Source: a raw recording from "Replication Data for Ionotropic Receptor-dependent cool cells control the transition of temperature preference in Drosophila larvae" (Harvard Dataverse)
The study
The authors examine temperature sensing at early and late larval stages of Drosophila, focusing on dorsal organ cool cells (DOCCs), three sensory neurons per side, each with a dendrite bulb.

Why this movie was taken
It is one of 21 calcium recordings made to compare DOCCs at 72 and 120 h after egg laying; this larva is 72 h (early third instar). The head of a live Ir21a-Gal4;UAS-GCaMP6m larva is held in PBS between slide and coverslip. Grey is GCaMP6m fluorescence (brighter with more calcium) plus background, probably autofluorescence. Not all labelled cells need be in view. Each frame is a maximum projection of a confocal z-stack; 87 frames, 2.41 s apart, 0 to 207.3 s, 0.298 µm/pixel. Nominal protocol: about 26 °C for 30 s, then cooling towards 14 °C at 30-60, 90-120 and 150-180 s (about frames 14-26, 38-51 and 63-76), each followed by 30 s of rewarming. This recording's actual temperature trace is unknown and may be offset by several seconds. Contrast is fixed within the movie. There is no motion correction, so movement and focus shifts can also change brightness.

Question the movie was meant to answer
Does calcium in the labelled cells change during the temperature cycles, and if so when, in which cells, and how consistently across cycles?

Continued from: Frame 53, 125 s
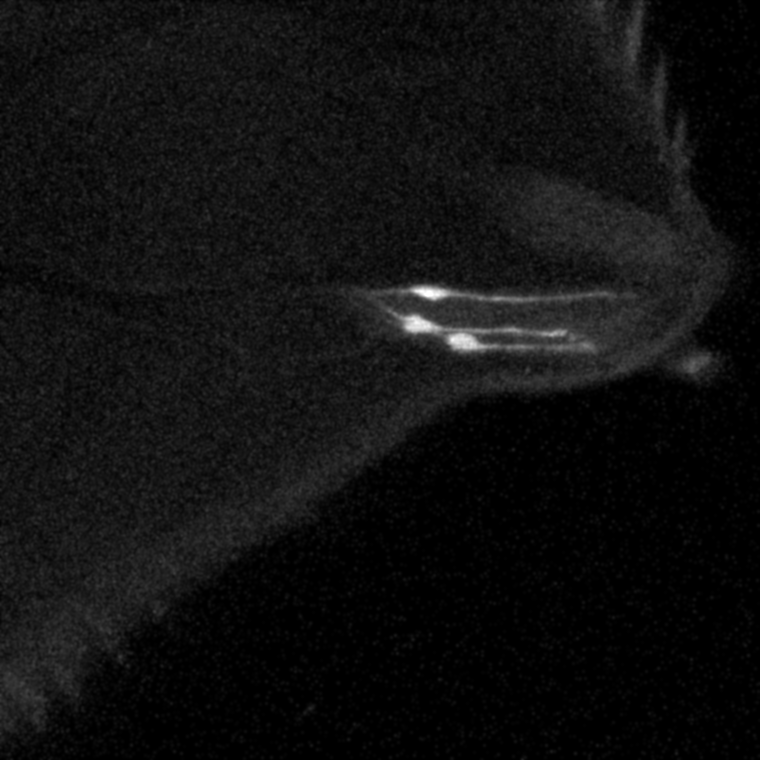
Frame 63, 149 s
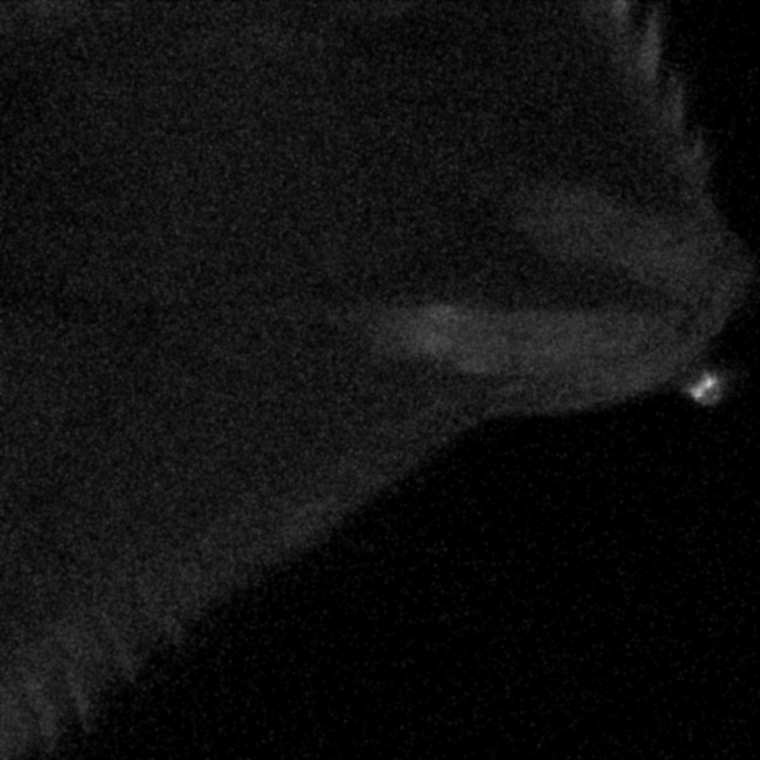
All three cool cells switch off for a second time, so calcium again falls during nominal rewarming. Somata and dendrites dim together by 130 s and further by 133 s while their outlines stay crisp, so this is a real calcium fall and not defocus. By 137 s the dendrites are nearly gone, and by 142 s only faint somata remain. The cells have half shut off about 7-9 s after the nominal switch, somewhat sooner than the 9-13 s of the first cycle. Cold-activated receptors are probably closing while pumps clear the calcium. The three cells decline almost in parallel, so the upper cell's slower shut-off is now slight, and the late cell does not consistently stop first.

Signal then stays low through 149 s, with no third response yet. By 142-147 s the two early somata are again at less than half of their signal at the start of the recording, with outlines still traceable, which supports suppression by warming below the initial level. The head shifts and the tip spot sharpens at 149 s, as it did at 29 and 89 s, and it blurred near 62 and 122 s. This regular 60 s rhythm suggests a thermal focus shift that follows the temperature cycle, with muscle contraction adding irregular movement.

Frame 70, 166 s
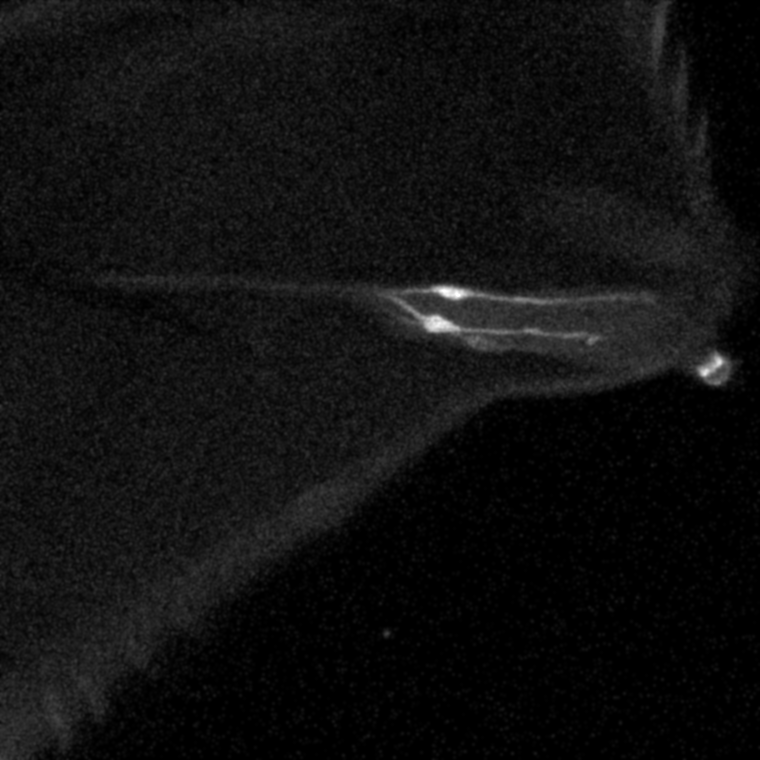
The cool cells switch on for a third time, so calcium has now followed all three nominal coolings. They stay quiet through 159 s. At 162 s the upper soma and both axons begin to show; by 164 s the upper soma and dendrite are bright while the middle soma is only partway up, and by 166 s both are bright. The surrounding organ does not brighten much, which supports calcium entry, though the head shift by 159 s probably improved focus too. The axons' early appearance could reflect fast calcium rises in thin processes or this refocusing.

The upper cell's small lead, uncertain at 99 s, now repeats at under 2 s. The third cell is again only a dim outline at 166 s, consistent with its later onset.

The two early cells reach half their rise later after each nominal switch, roughly 3-4, 9 and 13-14 s, yet the second shut-off came slightly sooner than the first. A fixed offset therefore does not fit. The focus shift that accompanies each cycle recurred at 29, 89 and 149 s, so the cooling device probably kept time. The cells may have adapted, or may start from a warmer point or deeper suppression; without the temperature trace these cannot be separated.

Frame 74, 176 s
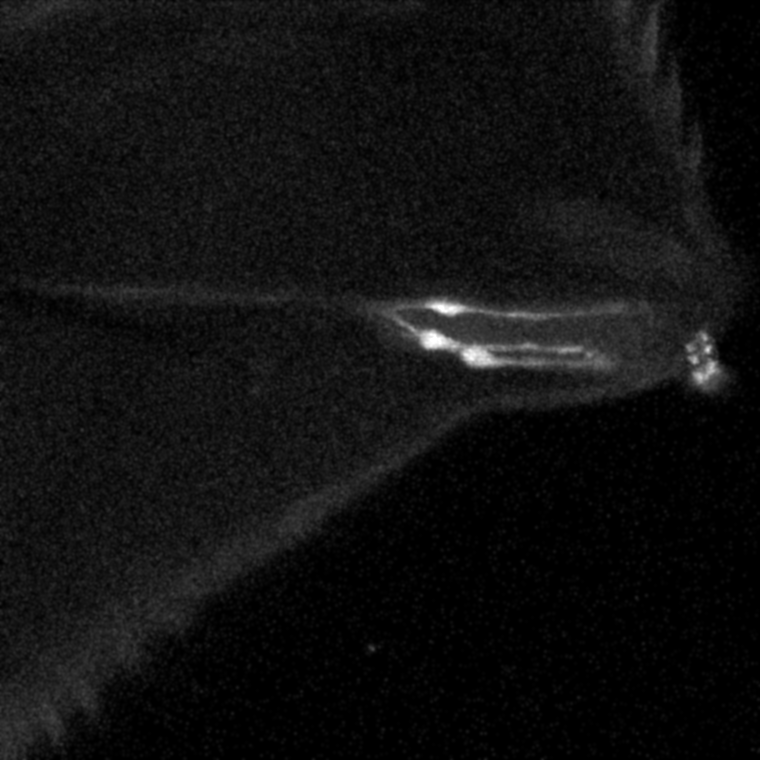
The third cool cell joins the third cooling response, completing the same order of recruitment for a third time. Its soma is a dim outline at 166 s, clearly brighter at 169 s, and close to its neighbours by 171-174 s, while its dendrite lights up to the probable bulb. The head barely moves between 166 and 171 s, and the other two cells and the tip spot stay about equally sharp. This is the cleanest evidence yet that the delay is a real late calcium rise rather than refocusing.

The cell trails the upper one by about 6 s, similar to the second cycle and half the lag of the first. Its own start has moved little, coming roughly 15, 15 and 18 s after the three nominal switches; the lag shortened because the two early cells started later. This steadier timing suits a B-type cell that needs colder tissue or integrates more slowly, and it suggests that the early cells are the ones whose responsiveness shifted most between cycles.

By 176 s all three cells remain active. The head then shifts, the third dendrite broadens, and the tip spot breaks into several dots, probably repeated images of a moving cuticular structure, so none of this implies a calcium change.

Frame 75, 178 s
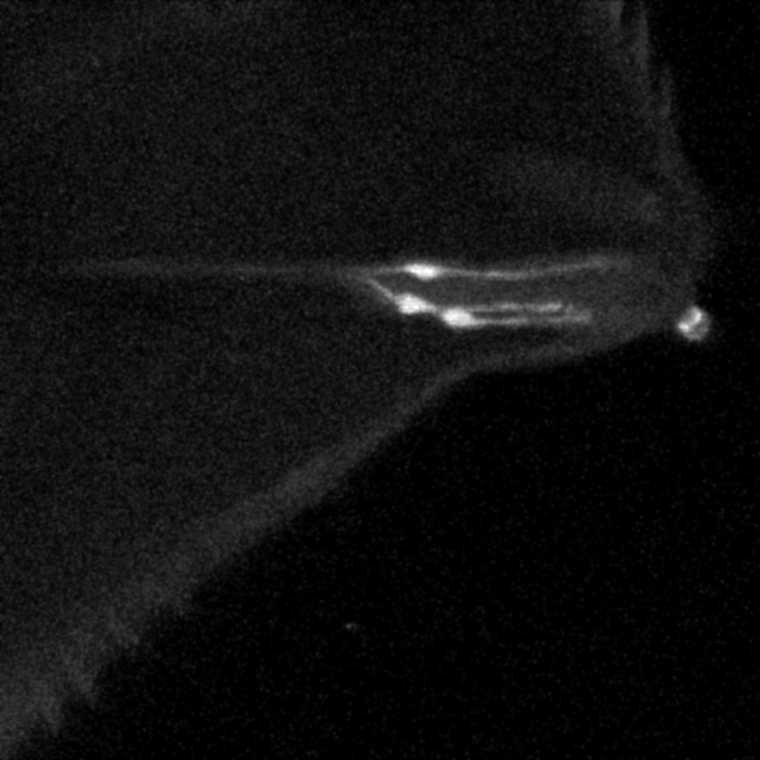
All three cool cells remain active in the third cooling, and calcium shows no clear change over this 2.4 s. Their somata stay bright and their dendrites lit to the probable bulbs; the slight greying of the middle soma and dendrites is too small to separate from movement. Sustained cold drive still explains the plateau best. The plateau itself is lower than in the first cooling, by about a fifth in the middle dendrite, which does not saturate, and by a similar amount in the somata. The cells may be adapting, the cooling may be weaker, or the indicator may have bleached.

The tissue also moves. The three neurons shift rearward and sideways together, with dendrite lengths almost unchanged, while the tip spot follows sideways but moves rearward less. The gap between dendrite endings and tip spot therefore widens, further evidence that the tip spot is not made of these endings. Similar rearward movement of the somata occurred at 41 s. The body wall farther back moves sideways by less than half as much and hardly rearward at all, so muscle contraction that bends or retracts the head explains this better than drift of the whole preparation.

The tip spot is again one compact ring, which supports reading its several dots at 176 s as repeated images from movement.

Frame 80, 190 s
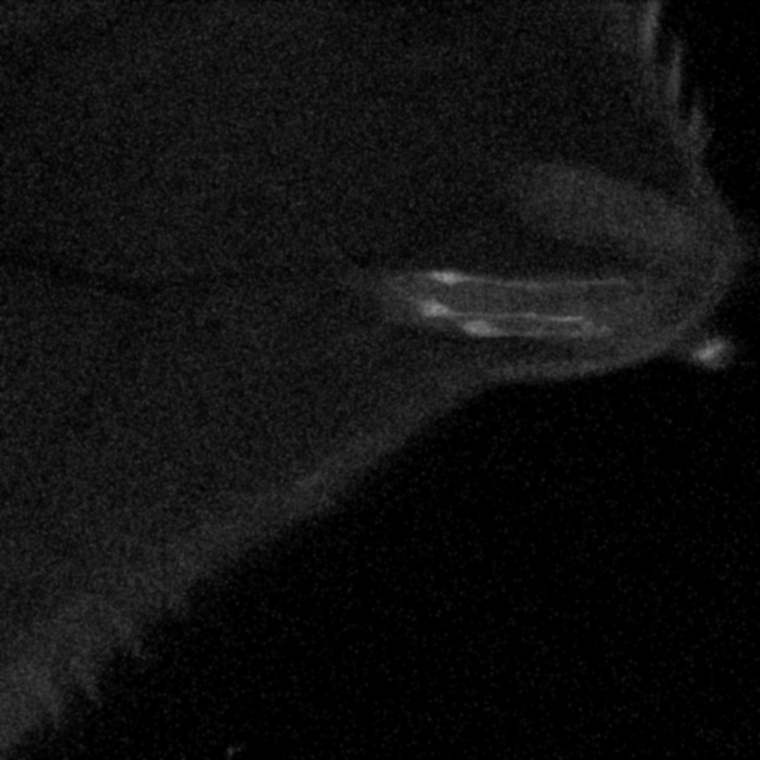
All three cool cells begin to switch off for the third time. Their calcium stays high through 183 s, eases at 186 s, then falls clearly by 188 and 190 s in somata and dendrites together, with no convincing order among cells. The dendrites remain traceable to their probable bulbs and the surrounding organ keeps its brightness, so a real fall fits better than defocus alone. Warming probably closes the cold-activated receptors. Depth or tilt also changes: the axon tract fades by 183 s, before the somata, and the tip spot blurs, so the axon's dimming is again not evidence of lost signalling.

The cells are half off about 7-8 s after the nominal switch, sooner than the 9-13 s of the first cycle, although onset came later each cycle. The active period has therefore shortened at both ends: in the two early cells it lasts about 23-25 s at half height, against 27-31 s in the second cycle and 36-40 s in the first. The late cell's period shortens less, from about 25 to 18 s. Reduced sensitivity, or cooling that is weaker or starts warmer, could cause this. A response that starts later and ends sooner is what a smaller effective drive would give.

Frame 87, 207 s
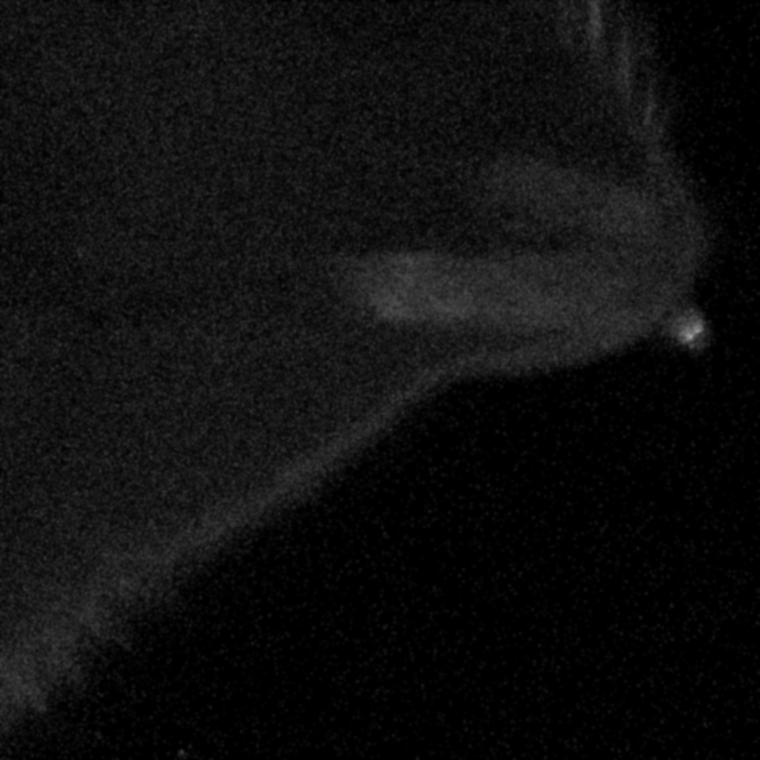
All three cool cells finish switching off, so calcium has now risen and fallen with each of the three nominal cycles. Somata and dendrites dim further at 193 s while still well outlined. The dendrites are almost lost by 195 s and only faint somata remain by 198 s, with no convincing order among cells. The dendrites may vanish first simply because they are thin and sink into the organ's background, or because calcium clears faster from thin processes. Cold-activated receptors have probably closed while pumps restore low calcium.

By 198 s the two early somata are again at about half or less of their signal before the first cooling, as after both earlier rewarmings. Suppression by warming is a likely cause, though bleaching of the indicator may now contribute. From 202 s the somata blur into the organ. The upper soma's faint return at 205 s comes with head movement and no real gain in total signal, so it is better read as refocusing than a new response. The head then retracts by 207 s. Focus shifts came at 29, 89 and 149 s, each just before cooling; the tip spot sharpens only weakly now, so this last movement may be unrelated.

Across the recording, the same three cells respond every time, the third always last to start, while shut-off is nearly synchronous.

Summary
Dorsal organ cool cells convert cooling into depolarization, through Ir21a, Ir25a and Ir93a receptors in other work [PMC11459462], and their axons carry the signal toward the brain. Three probable cool cells, each with a forward dendrite, responded to all three nominal coolings here. Two of them, probably the A-type cells, switched on at 31-36 s; the third, probably the B-type cell, followed by 46 s and matched them by 48-51 s. All stayed active until about 65 s and were nearly off by 82 s. The second response began at 99-101 s, with the third cell joining at 106 s, and ended over 125-142 s. The third began at 162-166 s, with the last cell joining at 169-174 s, and ended over 186-198 s. After each rewarming the two early cells sat at about half or less of their initial signal, so warming probably suppressed them. Rewarming probably closed the receptors while pumps cleared calcium. The head moved repeatedly and focus shifted with the temperature cycle, but surrounding tissue did not brighten comparably and the dendrites often dimmed while still sharp, so real calcium changes explain the main rises and falls.

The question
Yes: calcium rose during each nominal cooling and fell during each rewarming in the same three cells. The clearest evidence is quiet versus active cells (0 and 29 s against 36-58 s; 96 against 111 s; 159 against 174 s) and falls with crisp outlines (130-133 and 193 s). Order was consistent: the third cell always started last, by about 12, 6 and 5 s, and shut-off was synchronous within about 4 s. Timing and size were not constant: onset of the early pair slipped later, shut-off came slightly sooner, and the plateau fell by about a fifth. The movie answers clearly whether, when and in which visible cells calcium changes. It answers only partly how amplitudes, thresholds and warm inhibition compare, because somata saturated, focus shifted and the actual temperature is unknown. One 72 h larva cannot address the age comparison.

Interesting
1. The third cell starts late but stops with its neighbours. It is the most anterior soma, with the shortest dendrite (about 40 µm against 46 and 60 µm), which matches the slower B-type cool cell; B-type somata contain less IR93a [PMC11459462]. Its dendrite ends beside its neighbour's, so a local temperature difference is unlikely. The delay is certain (cleanest at 166-171 s) and the identity likely; whether it needs more cooling or integrates more slowly is open. Slow ramps and cold steps with recorded temperature, plus raising IR93a in this cell, would test it.

2. The early pair's half-rise slips from 3-4 to 9 to 13-14 s after each nominal switch, while the third cell holds at about 15, 15 and 18 s, so its lag shrinks because the others slow down. A merely delayed stimulus would have moved all three cells equally, and the focus shifts kept a 60 s rhythm. Active periods in the pair shorten from 36-40 to 23-25 s. Three other 72 h larvae in this dataset also respond later and more weakly each cycle, so this is not peculiar to one animal. I am confident of the slip, unsure whether adaptation, warm suppression or a drifting temperature causes it. Repeated, measured cycles with varied rests would separate them.

3. The early cells' signal after rewarming is about half or less of its level before the first cooling, although the next coolings still drive strong responses. This suggests that the cells were partly active at the nominal 26 °C and were then suppressed by warming. I am fairly sure of the drop, less sure of its cause, since bleaching and temperature may contribute. Holding the larva at a steady, measured temperature after a warming step would show whether the signal recovers.

